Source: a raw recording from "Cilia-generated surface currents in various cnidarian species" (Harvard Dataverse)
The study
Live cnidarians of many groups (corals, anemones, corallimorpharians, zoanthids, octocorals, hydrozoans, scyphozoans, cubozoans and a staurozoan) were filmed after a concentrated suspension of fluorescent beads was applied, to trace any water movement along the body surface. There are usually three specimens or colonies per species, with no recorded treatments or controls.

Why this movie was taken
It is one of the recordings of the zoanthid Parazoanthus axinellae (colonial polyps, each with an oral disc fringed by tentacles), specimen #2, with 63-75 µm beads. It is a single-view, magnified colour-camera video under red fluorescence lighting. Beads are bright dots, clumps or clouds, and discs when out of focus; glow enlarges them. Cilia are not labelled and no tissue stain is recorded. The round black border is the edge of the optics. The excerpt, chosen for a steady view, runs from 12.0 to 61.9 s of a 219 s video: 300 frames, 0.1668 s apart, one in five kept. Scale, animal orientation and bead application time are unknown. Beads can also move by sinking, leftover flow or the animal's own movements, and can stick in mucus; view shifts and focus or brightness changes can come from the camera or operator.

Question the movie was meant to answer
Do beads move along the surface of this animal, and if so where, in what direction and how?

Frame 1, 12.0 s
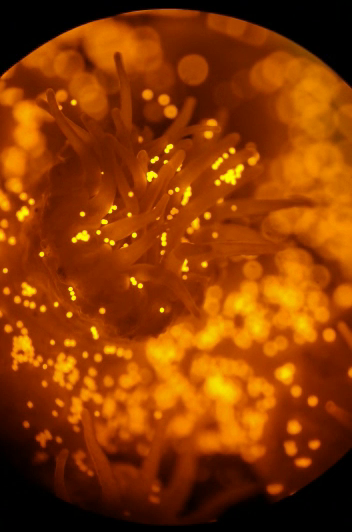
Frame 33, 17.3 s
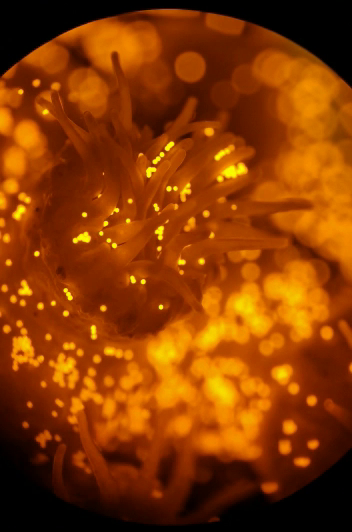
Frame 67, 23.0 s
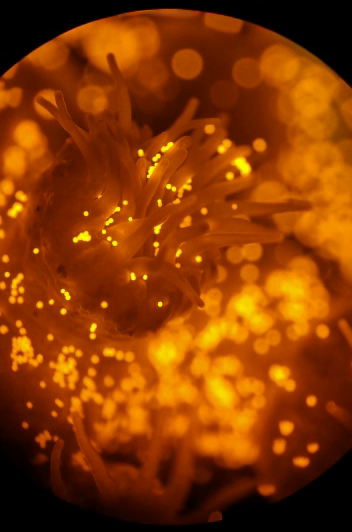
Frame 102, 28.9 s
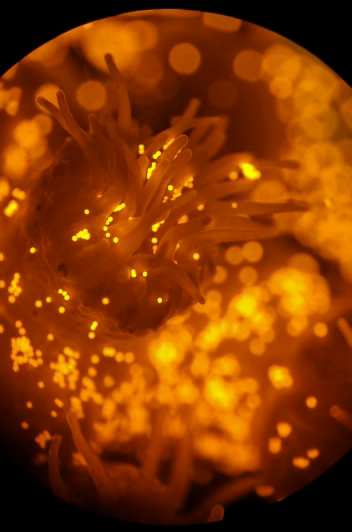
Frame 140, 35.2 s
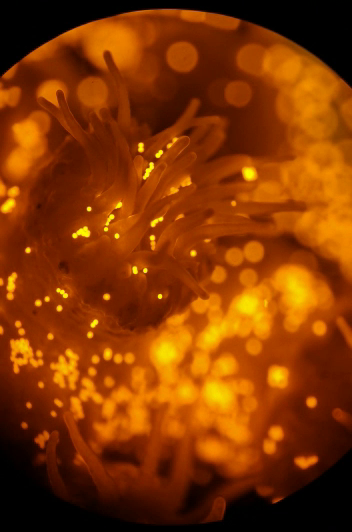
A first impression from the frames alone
Steady outward creep of flank beads past nearly fixed tissue marks. Seen: the outermost tracked flank bead moves away from the crown at a nearly even pace, about seven bead widths in 50 s. A nearby chain and group also move outward, while dark marks on adjacent tissue move little or another way. Established: anthozoan epithelia carry cilia and mucus, and particle rejection is known in relatives. Inference: the beads slide over the surface, probably in a mucus sheet moving outward as cleaning. The steady pace is less like a twitch and more like continuous transport, but cilia are unseen and body-wall stretch is not fully excluded.

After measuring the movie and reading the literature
Beads slide slowly outward over a zoanthid's flank
On the side of one zoanthid polyp, 12 of 17 tracked plastic beads crept outward, and one was seen sliding past a nearly fixed surface line, but sinking and drifting water could explain this, so active cleaning by the animal is not shown.

The untested part comes first: nothing here shows what drives the beads. The flank's slope, the cilia, the mucus and the water right beside the creeping beads were not measured, and no inert or cilia-arrested surface was filmed.

What is seen is a slow outward creep. On the left flank 15 of 17 tracks go left, 12 of them by more than 10 px. The outermost bead travels 37 px in 50 s, about seven bead widths, along a nearly straight path. A thin surface line stays at x = 26-29 while that bead goes from x = 41 to 5. Selected far patches move about 2 px or less, so this is not the camera. Sliding past a mark is shown for this one bead. For its neighbours, body movement may contribute: oral-side tissue rises 15-25 px and a few weak patches near the group go left 5-8 px.

The pace is not very even. The bead almost stopped at about 5-10 s, and three neighbouring beads converged instead of moving together. That looks more like objects sliding or rolling separately than one moving mucus sheet.

Passive forces are sufficient. The larger beads are denser than seawater and sink at up to 1 cm/min. I infer a creep of about 10 um/s, roughly one fifteenth of that limit. The outer bead changes depth as it goes. In 27 of 28 tracks free particles drift left, the direction of the creep, but 24 of the 28 lie in the top strip and none on the flank, so drag on these beads is inferred.

The other specimens are mixed. Specimen 3 has 19-20 of 21 relative movers going outward, but in only 7 clusters; specimen 1 has 0 of 50. Free particles near specimen 3's rafts run in mixed directions, mostly not with the rafts, so drift does not explain them, while sinking or mucus transport could. Specimen 1 speaks against a general behaviour.

The source paper, PMC13111671, says Parazoanthus showed no surface-associated flows, and that in relatives the foot and stalk push beads toward the disc. I found no description of this creep there. In black corals, cilia move particles at about 270-340 um/s (PMC13319206). My searches found no measurement of particle cleaning in Parazoanthus.

Verdict: the creep is real, and sliding is shown for one bead and likely for others. Outward mucus cleaning is not shown; passive sliding is likelier. The next test is still water with outward set uphill.

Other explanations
1. Mucus sheet or strands moved outward by cilia (the reader's reading), about 0.18. For: outward in two specimens; thread-like lines near the beads; rafts in specimen 3 do not follow most free particles. Against: no cilia or moving mucus seen; the line stays while the bead passes; neighbours differ in speed and converge; absent in specimen 1; the paper scores Parazoanthus as flowless, and stalks of relatives push beads toward the disc.
2. Stretch or movement of the body wall, about 0.12 as the main cause. For: tissue moves up to 25 px, and a few weak patches near the group go left 5-8 px. Against: the outer bead passes a fixed line. Only that one bead excludes it; for the chain and group it may contribute.
3. Beads in open water, not touching, about 0.04. For: same direction as drift in the upper view. Against: about 15 times slower than free particles, and bead-lit glow follows on the adjacent surface.
4. Camera shift, splice or tracking error, about 0.01. Selected far patches move about 2 px or less and the bead's kymograph is continuous.

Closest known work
PMC13111671 (opened, partly read; source paper, nearest). Same: genus, bead method, question. Differs: reports no surface flow in Parazoanthus; in relatives the stalk pushes beads toward the disc, opposite to the creep here. Left as new: only a slow outward slide of large beads in 2 of 3 specimens, cause untested, which does not by itself contradict that verdict.
PMC13319206 (opened, passages; black corals). Same: particles carried along a cnidarian surface, with cilia seen. Differs: averages of 271-341 um/s, roughly 30 times the inferred creep here.
PMC7200650 (not opened, abstract start seen). Same: ciliary flow at a coral surface, with arrested cilia as a control. Differs: vortices, not outward creep.
PMC12626907 (not opened, abstract start seen). Same: particle transport by cilia and mucus. Differs: sponge.
PMC9473484 (not opened, abstract start seen). Same: clearing particles in mucus. Differs: sponge "sneezing".
Searches showed no measurement of particle cleaning in Parazoanthus; this covers only openly licensed PMC titles and abstracts.

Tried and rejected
- Stretching tissue as the cause: rejected for the one bead that passes a line fixed at x = 26-29; not excluded for the chain and group.
- A single moving mucus sheet: not supported; neighbours converge.
- Camera drift: rejected.
- Automatic residuals: a rough map only. Patches can lock on tentacles, blurred beads or bead-lit glow. My first count for specimen 3 (22 of 26) included fast free particles and many beads per raft; corrected to 19-20 of 21 in 7 clusters. In this movie the outward majority falls to 5 of 8 with one choice of centre, and the outermost bead had too few close patches to be included.
- "Rafts in specimen 3 move against the water": weakened after checking locally; directions there are mixed.
- "Drift pushes the flank beads in this movie": not testable on the flank itself, 0 free tracks there.
- Specimen 1: the free-particle detector found 1 track, but swirling beads were seen by the other tracker, so drift is weak, not zero.
- A software error stopped a region-by-region shift check; a check was used instead.
- Projection, averaging or excerpting: the movie is one 2-D view with no averaging. Projection cannot make a bead pass a nearby surface line if both are at the same depth, but it hides slope and depth. Keeping one frame in five cannot create a 50 s displacement. The 50 s of 219 s excerpt, chosen for steadiness, may not be typical, and residual flow early after bead application cannot be judged.

